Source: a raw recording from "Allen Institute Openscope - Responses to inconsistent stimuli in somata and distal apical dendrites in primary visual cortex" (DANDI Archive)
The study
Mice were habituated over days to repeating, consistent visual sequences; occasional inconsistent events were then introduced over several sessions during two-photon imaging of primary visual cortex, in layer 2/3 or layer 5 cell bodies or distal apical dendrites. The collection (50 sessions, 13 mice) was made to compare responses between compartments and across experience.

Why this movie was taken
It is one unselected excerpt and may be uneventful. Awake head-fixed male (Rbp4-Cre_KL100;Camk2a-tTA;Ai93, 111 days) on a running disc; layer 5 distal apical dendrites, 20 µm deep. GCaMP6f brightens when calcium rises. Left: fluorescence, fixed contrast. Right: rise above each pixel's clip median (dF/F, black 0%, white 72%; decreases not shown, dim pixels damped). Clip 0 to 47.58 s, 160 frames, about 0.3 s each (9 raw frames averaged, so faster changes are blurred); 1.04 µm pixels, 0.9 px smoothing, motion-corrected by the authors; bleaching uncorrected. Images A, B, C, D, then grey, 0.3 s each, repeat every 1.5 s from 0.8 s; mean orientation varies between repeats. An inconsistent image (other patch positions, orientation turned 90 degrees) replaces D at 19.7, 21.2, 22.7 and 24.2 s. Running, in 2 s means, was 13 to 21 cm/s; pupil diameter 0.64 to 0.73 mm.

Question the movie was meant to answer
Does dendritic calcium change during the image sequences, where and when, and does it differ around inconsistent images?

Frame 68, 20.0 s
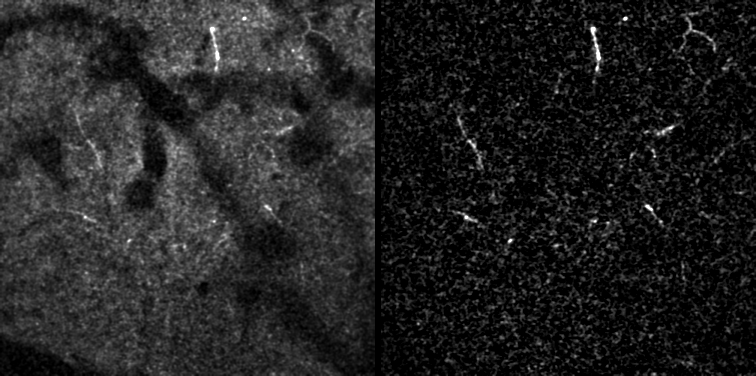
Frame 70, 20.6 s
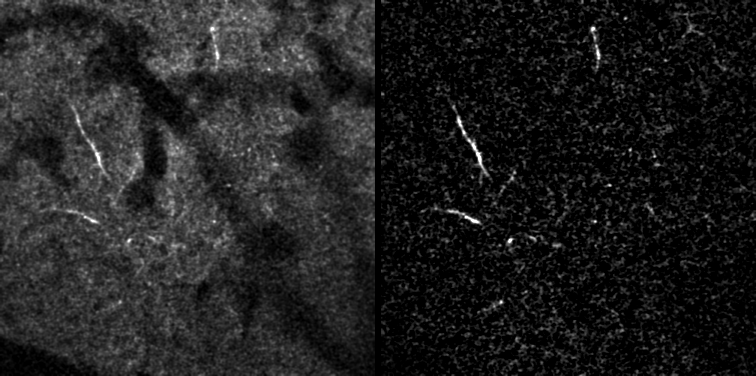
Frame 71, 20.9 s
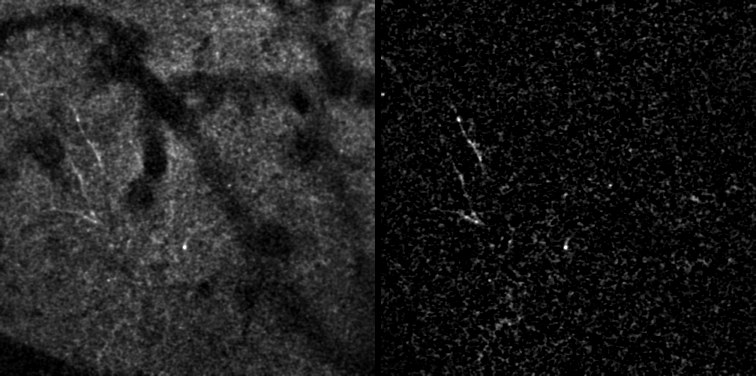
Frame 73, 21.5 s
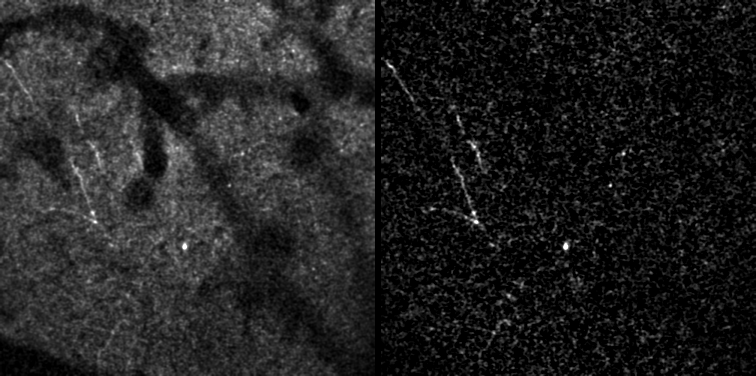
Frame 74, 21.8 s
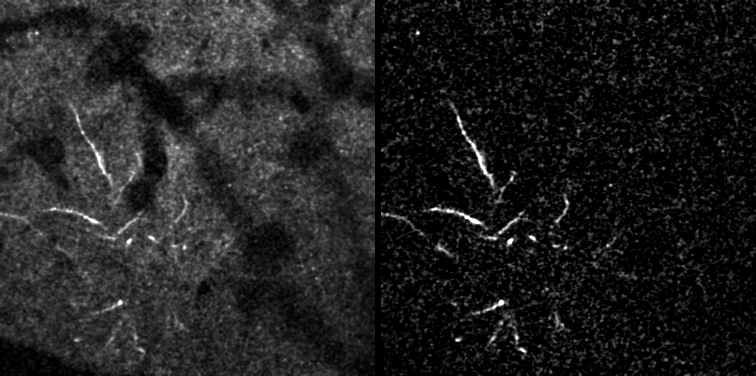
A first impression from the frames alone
Wide tuft events follow the first three inconsistent images at a repeated delay, with a changing cast of branches. Seen: wide events peak at 20.3, 21.8 and 23.3 s, about 0.6 s after inconsistent images at 19.7, 21.2 and 22.7 s. They cover more dendrite than any event during expected sequences. The fourth image is followed by a smaller event at 24.8 s. The late pair dominates trials 1 and 2 but is nearly silent in trial 3, when other branches take over. Inference: the drive may be shared while the responding neurons rotate through adaptation, refractoriness or the orientation of each repeat. Surprise, the turned orientation and slower running cannot be separated here.

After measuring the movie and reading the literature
Unexpected images lit different dendrites on successive trials
In one stretch of one mouse's recording, three of four unexpected pictures were each followed within a second by an unusually wide burst of activity in nerve-cell branches, with the same branches in the first two bursts and others in the third, but none of eight unexpected pictures in three other movies did this, and such a change of branches is also usual between bursts without unexpected pictures.

Two limits come first. The decisive test, aligning every wrong image in the session by orientation and running speed, could not be run from these clips. And the effect did not replicate: none of 8 wrong images in three other Gabor movies was followed by a wider event than familiar sequences give.

The calcium of distal tufts of layer 5 neurons was followed for 48 s while a running mouse saw a familiar image sequence, four times ending in a wrong image. In this clip the reader's description holds. Active dendrite peaks at 20.35, 21.85 and 23.35 s, each 0.65 s after a wrong image; 3 of 4 wrong images, against 0 of 27 familiar sequences, exceed 1545 pixels. Every threshold tried agrees. Image shifts are at most 0.2 pixel. Averaging nine frames limits the timing to about 0.3 s and may merge several cells into one event.

Neuropil without bright branches rises after all 4 wrong images, above all 26 familiar sequences. Vessels brighten too, and a full vessel correction leaves 3 or 4 of 4 depending on the mask, so stray or scattered light may contribute. The fourth wrong image brings no wide event.

Events 1 and 2 share branches (62% against 4% by chance); event 3 shares almost none with either (about 7%, within chance). The prominent left pair fires fully twice, 1.5 s apart, with no evident new transient in trial 3. But a changed cast is the rule: 14 of 18 other successive pairs of wide events, in this clip and three others, also overlap no more than chance. The handover is therefore not special to wrong images; the repeat is the less usual part. One long dendrite at 21.25 s was already rising before or at the second wrong image, so it need not be evoked by it. In the same mouse comparably wide events occur without violations.

The nearest paper opened, from the source group, reports that layer 5 distal dendrites respond more to wrong than expected images by their third session and that orientation can be decoded (PMC10860604). Wrong images keep their positions within a session but take a new mean orientation each time, and layer 5 tufts mostly fire as whole units. I infer, without a test, a known population response carried by sparse, tuned, unreliable neurons. Adaptation, rotation and surprise itself are untested. What is left as new is only a trial-by-trial description of one block, which I did not find in the passages read.

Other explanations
(1) Chance clustering of spontaneous tuft events. For: wide events at 28.4 and 31-32 s here, 40 s in session 2, and 8.4, 17.1 and 34.4 s in session 1; one block; 0 of 8 U elsewhere. Against: three peaks at the same lag; neuropil on 4 of 4. About 0.2.
(2) Different sensory content rather than surprise: U has other patch positions and is turned 90 degrees, so less-adapted neurons respond. For: stimulus design; the authors concede the confound for single ROIs. Against: they argue it is unlikely for population averages. Not separable here; compatible with the best explanation; about 0.5 as a major contributor.
(3) Arousal or running. For: running is 13 cm/s at 20-22 s, pupil 0.72 mm at 22-24 s. Against: the same running dip at 14-16 s and pupil peak at 16-18 s came with a neuropil rise of about 3 units at 16.2 s but no wide branch event; the authors find no significant U-D behavioural difference. About 0.1 as sole cause; it may contribute to neuropil.
(4) Adaptation, refractoriness or active rotation of the ensemble. For: the late pair is silent in trial 3. Against: it fired at full size twice 1.5 s apart, and turnover is the rule between wide events without U (14 of 18). Four trials cannot test it. About 0.05.
(5) Motion, focus or stray light. Against for branches: shifts at most 0.2 px, no negative counterpart, branch shapes. Below 0.02 for branches. For the neuropil rise a light or scatter part is not excluded, since vessels rise on 3 of 4 U beyond the expected maximum.

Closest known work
NEAREST: PMC10860604 (opened): same project, dendrites and stimuli. Same: larger dendritic responses to U than D by session 3; orientation information in U responses. Differs: ROI and trial averages. Left as new: only the description of which branches repeat or change over four successive U in one block.
PMC10192216 (opened): source dataset paper; methods and example ROI traces, no statistics.
PMC6974354 (opened, passages): V1 layer 5 tuft signals are widespread and highly correlated within a neuron (sibling branches r about 0.92; about 3% branch-specific), increased by visual stimulation and locomotion. Same: tuft-wide events; supports reading branch sets as whole neurons. Differs: sparse labelling, gratings, no violations.
PMC9981605 (opened, passages): unexpected gratings raise the gain of orientation-selective V1 responses; a model combines adaptation and expectation for trial variability. Differs: V1 neurons, not layer 5 tufts.
PMC13648692 (not opened, abstract only): V1 population dimensions separating adaptation from expectation.
PMC10860604 cites Homann et al. 2022 (not opened), whose title reports excess V1 activity to novel stimuli.

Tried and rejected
Motion or focus: rejected (shifts at most 0.2 px; the fall in frame-to-mean correlation tracks activity). Display scaling: rejected, the left panel alone reproduces it. Threshold choice: rejected, 10 of 10 settings. Averaging of 9 raw frames: cannot create branch sets, but fixes delays only to about 0.3 s and can merge separate cells' events into one 'wide' event. Excerpting: one block in an unselected clip could by itself give the impression of a repeatable effect. Strict four-trial locking of wide events: not supported (3 of 4). U-evoked origin of the whole cluster: not supported for the 21.25 s dendrite. Turnover as something special to U: rejected. Replication in other Gabor clips: failed (0 of 8 U). Stray light: not excluded for part of the neuropil rise. Display percent changes not used as true dF/F, because the display subtracts an offset. Orientation- and speed-matched comparison: could not be run.

